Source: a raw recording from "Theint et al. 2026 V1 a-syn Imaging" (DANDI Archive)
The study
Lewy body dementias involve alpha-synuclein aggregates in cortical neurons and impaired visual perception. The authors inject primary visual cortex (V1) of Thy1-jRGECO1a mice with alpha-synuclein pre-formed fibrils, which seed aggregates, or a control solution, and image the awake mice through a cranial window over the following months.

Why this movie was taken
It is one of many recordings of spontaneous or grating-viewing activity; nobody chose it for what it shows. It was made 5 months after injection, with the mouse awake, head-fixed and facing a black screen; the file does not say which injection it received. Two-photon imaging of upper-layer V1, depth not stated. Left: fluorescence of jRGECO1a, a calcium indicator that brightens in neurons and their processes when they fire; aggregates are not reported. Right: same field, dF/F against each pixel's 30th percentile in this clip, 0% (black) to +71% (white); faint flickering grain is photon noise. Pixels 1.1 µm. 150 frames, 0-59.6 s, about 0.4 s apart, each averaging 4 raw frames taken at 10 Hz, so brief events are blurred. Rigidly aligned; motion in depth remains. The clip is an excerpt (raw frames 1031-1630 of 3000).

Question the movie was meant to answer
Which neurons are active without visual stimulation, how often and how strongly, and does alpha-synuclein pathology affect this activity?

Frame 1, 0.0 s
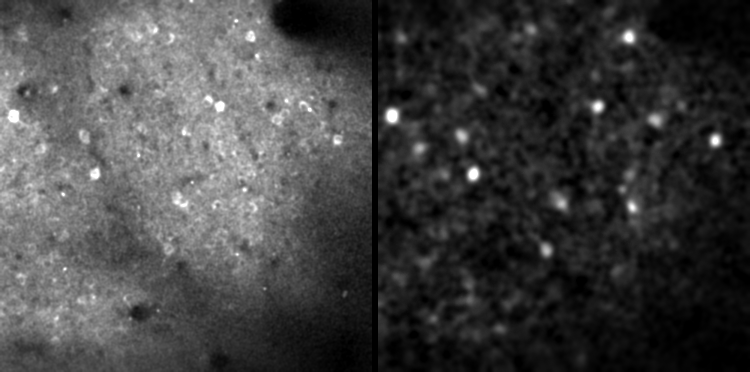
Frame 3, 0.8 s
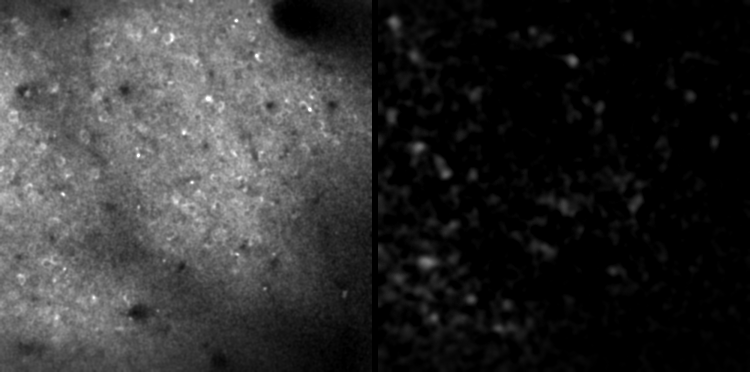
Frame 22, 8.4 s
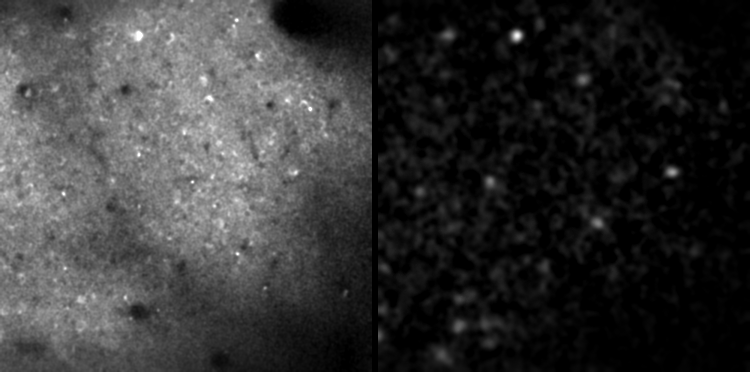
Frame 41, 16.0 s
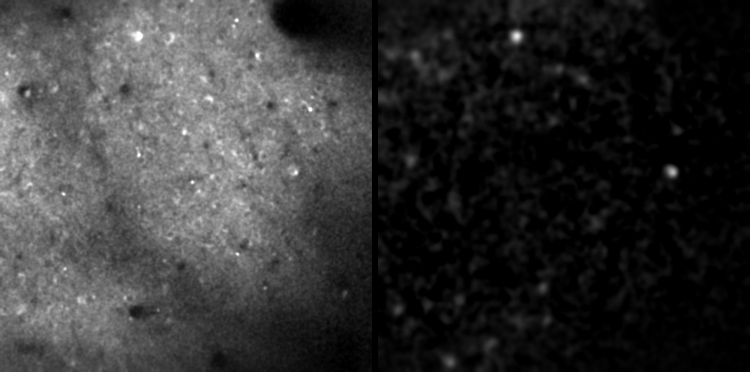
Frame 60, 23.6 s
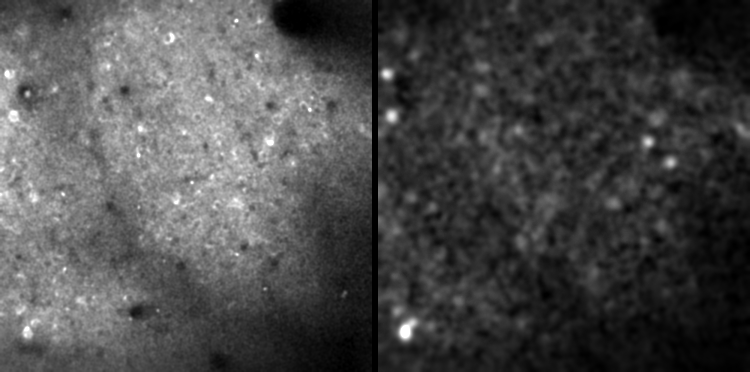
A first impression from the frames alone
A distant pair recurs together and outlasts population pauses. Seen: the two somata bright at 0.0 s reappear together at 32.8 s, at 44.0-44.4 s and, not counted in the summary, as the two strongest signals in the deep 49.2 s lull. The left-of-centre member also stands out alone at 10.0 s and faintly at 39.6 s, both low-neuropil frames. Inference: the pair may share an input that persists when the broader drive fails, unlike an ensemble merely recruited by the field-wide rise. Ensembles in layer 2/3 are known; co-firing specifically into pauses is the part worth testing.

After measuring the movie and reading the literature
Two distant neurons co-fire; pause link unproven
Two mouse visual-cortex neurons about 110 µm apart lit up together in four episodes in one minute, two of them in momentary dips of the whole field, but they were not jointly active in 9 of 11 such dips and most tests show no preference for dips, so they look like an ordinary co-active pair.

The tests this claim most needs cannot be run here: the rest of the recording (this clip is 600 of 3,000 raw frames), the same cells in another session (no match found), and behaviour. Injection type is not stated, so nothing bears on alpha-synuclein.

What is seen: two cell bodies 110 µm apart brighten together in four episodes, at 0, 32.8, 44 and 49.2 s. At 32.8 and 49.2 s, with the field dim, they are the two brightest of 136 regions, above all 800 control discs. They are rising, so this is not leftover calcium. Static specks keep their contrast as diffuse signal falls about 10%, so focus or laser did not cause the dips.

The coupling is not a field-wide rise: r is 0.63 before and 0.64 after removing field brightness and other cells. Nor is it drift: r stays 0.53-0.58 with slow changes removed, and none of 135 time shifts reaches it. But a reader choosing among 9,180 pairs would often find one this strong, and onsets coincide in only 3 of 5 cases (P about 0.08).

Preference for dips is unproven. The pair is jointly active in 2 of 11 dim episodes. With fixed thresholds, 2 of 11 joint frames fall in the dimmest frames against 1.3 expected (P=0.41), and a threshold-free test finds nothing (P=0.69). One analysis goes the other way: with dips measured against a local average, 4 of 11 vs 1.3 (P=0.03-0.04) or 6 of 11 vs 2.2 (P=0.01-0.02), but not in the deepest dips, nor at a stricter event threshold, and uncorrected for 27 settings. 'Outlasts pauses' is wrong for these frames: the pair is silent at 48.0 s, and has fallen by 49.6 s while the field is still dim. Each cell also fires alone.

Processing helped the impression: the right panel clips below baseline, so a small dip looks black (inference), and 0.4 s averaging blurs order.

I read this as ordinary spontaneous co-activity by two neurons weakly tied to the population (about 75%). Cause and connection are untested. Two other cells join in 2 of 4 episodes, but mostly through slow shared changes, so a larger ensemble is not shown. An excess of distant correlated pairs survives drift removal in 2 of 4 other movies. Nearest opened paper: PMC8376248, which established spontaneous layer 2/3 ensembles by the same kind of shift test. What remains new is at most the inconsistent hint about dips. The source paper could not be opened.

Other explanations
1. Shared input that persists when the wider drive fails. For: fresh rises in frames 83 and 124; enrichment with locally detrended dips at some settings. Against: not jointly active in 9 of 11 dim episodes, silent at 48.0 s between its own bouts; no enrichment with fixed thresholds or the product test. About 8%.
2. Chance coincidence of two active cells picked by eye. For: the best shuffled pair reaches similar r; onset P about 0.08. Against: 0 of 135 shifts of this pair, raw or drift-removed. About 15%.
3. Artefact. Against: survives in linearised left-panel fluorescence, absent from 800 control discs, robust to ROI and neuropil settings; static bright puncta keep 98% of contrast in dips while background falls to 90%, so dips are not defocus or laser loss. About 2%. Processing does shape the impression: the right panel clips below the 30th percentile, so a 10% dip looks black (inference); averaging 4 raw frames hides timing below 0.4 s, so 'together' may be sequential and a dip may be partly out of step with the firing; the excerpt is 600 of 3,000 raw frames, so 'recurs' rests on four episodes.
4. Shared behavioural drive (whisking, running, arousal): compatible with the best explanation, untestable here.

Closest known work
Nearest: PMC8376248 (passages read), Long-term stability of cortical ensembles. Same: awake mouse visual cortex layer 2/3, two-photon, spontaneous activity, local-neuropil correction, pairs tested by circular shift; stable and single-session ensembles. Differs: GCaMP6, 5-min sessions, tracked cells; no analysis of population dips in the passages read. Left as new: at most a hint, inconsistent between tests, that one pair prefers local dips.
PMC13171287 (passages read), macaque V1/V4: weakly population-coupled neurons (soloists) follow ON-OFF changes less; A and B resemble soloists in this minute. Spikes, attention task, no distant pair.
PMC11934222 (passages read), rat nonREM: cites DOWN-state-firing cells (Todorova & Zugaro 2019, not opened), attributes its own anticorrelations to UP-state spikes. Sleep, ~100 ms silences.
PMC8643497 (passages read), fibril-seeded S1: pairwise correlations raised during whisking, not in stationary epochs. No individual pairs or dips.

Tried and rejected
Rejected: residual decay; population mean as common cause; photon noise, ROI or neuropil choice; defocus or laser dimming; slow drift as the source of the A-B correlation.
Not upheld: the four-cell ensemble of my first draft (partners largely share slow modulation); a general excess of distant pairs in all other movies (2 of 4 after drift removal).
Mixed: enrichment in dips.
Could not be run: following the pair in two same-animal movies. The method recovers a rotated, shifted half-movie average at 0.81, but fine matching gave at most 0.14; coarse candidates put A outside.

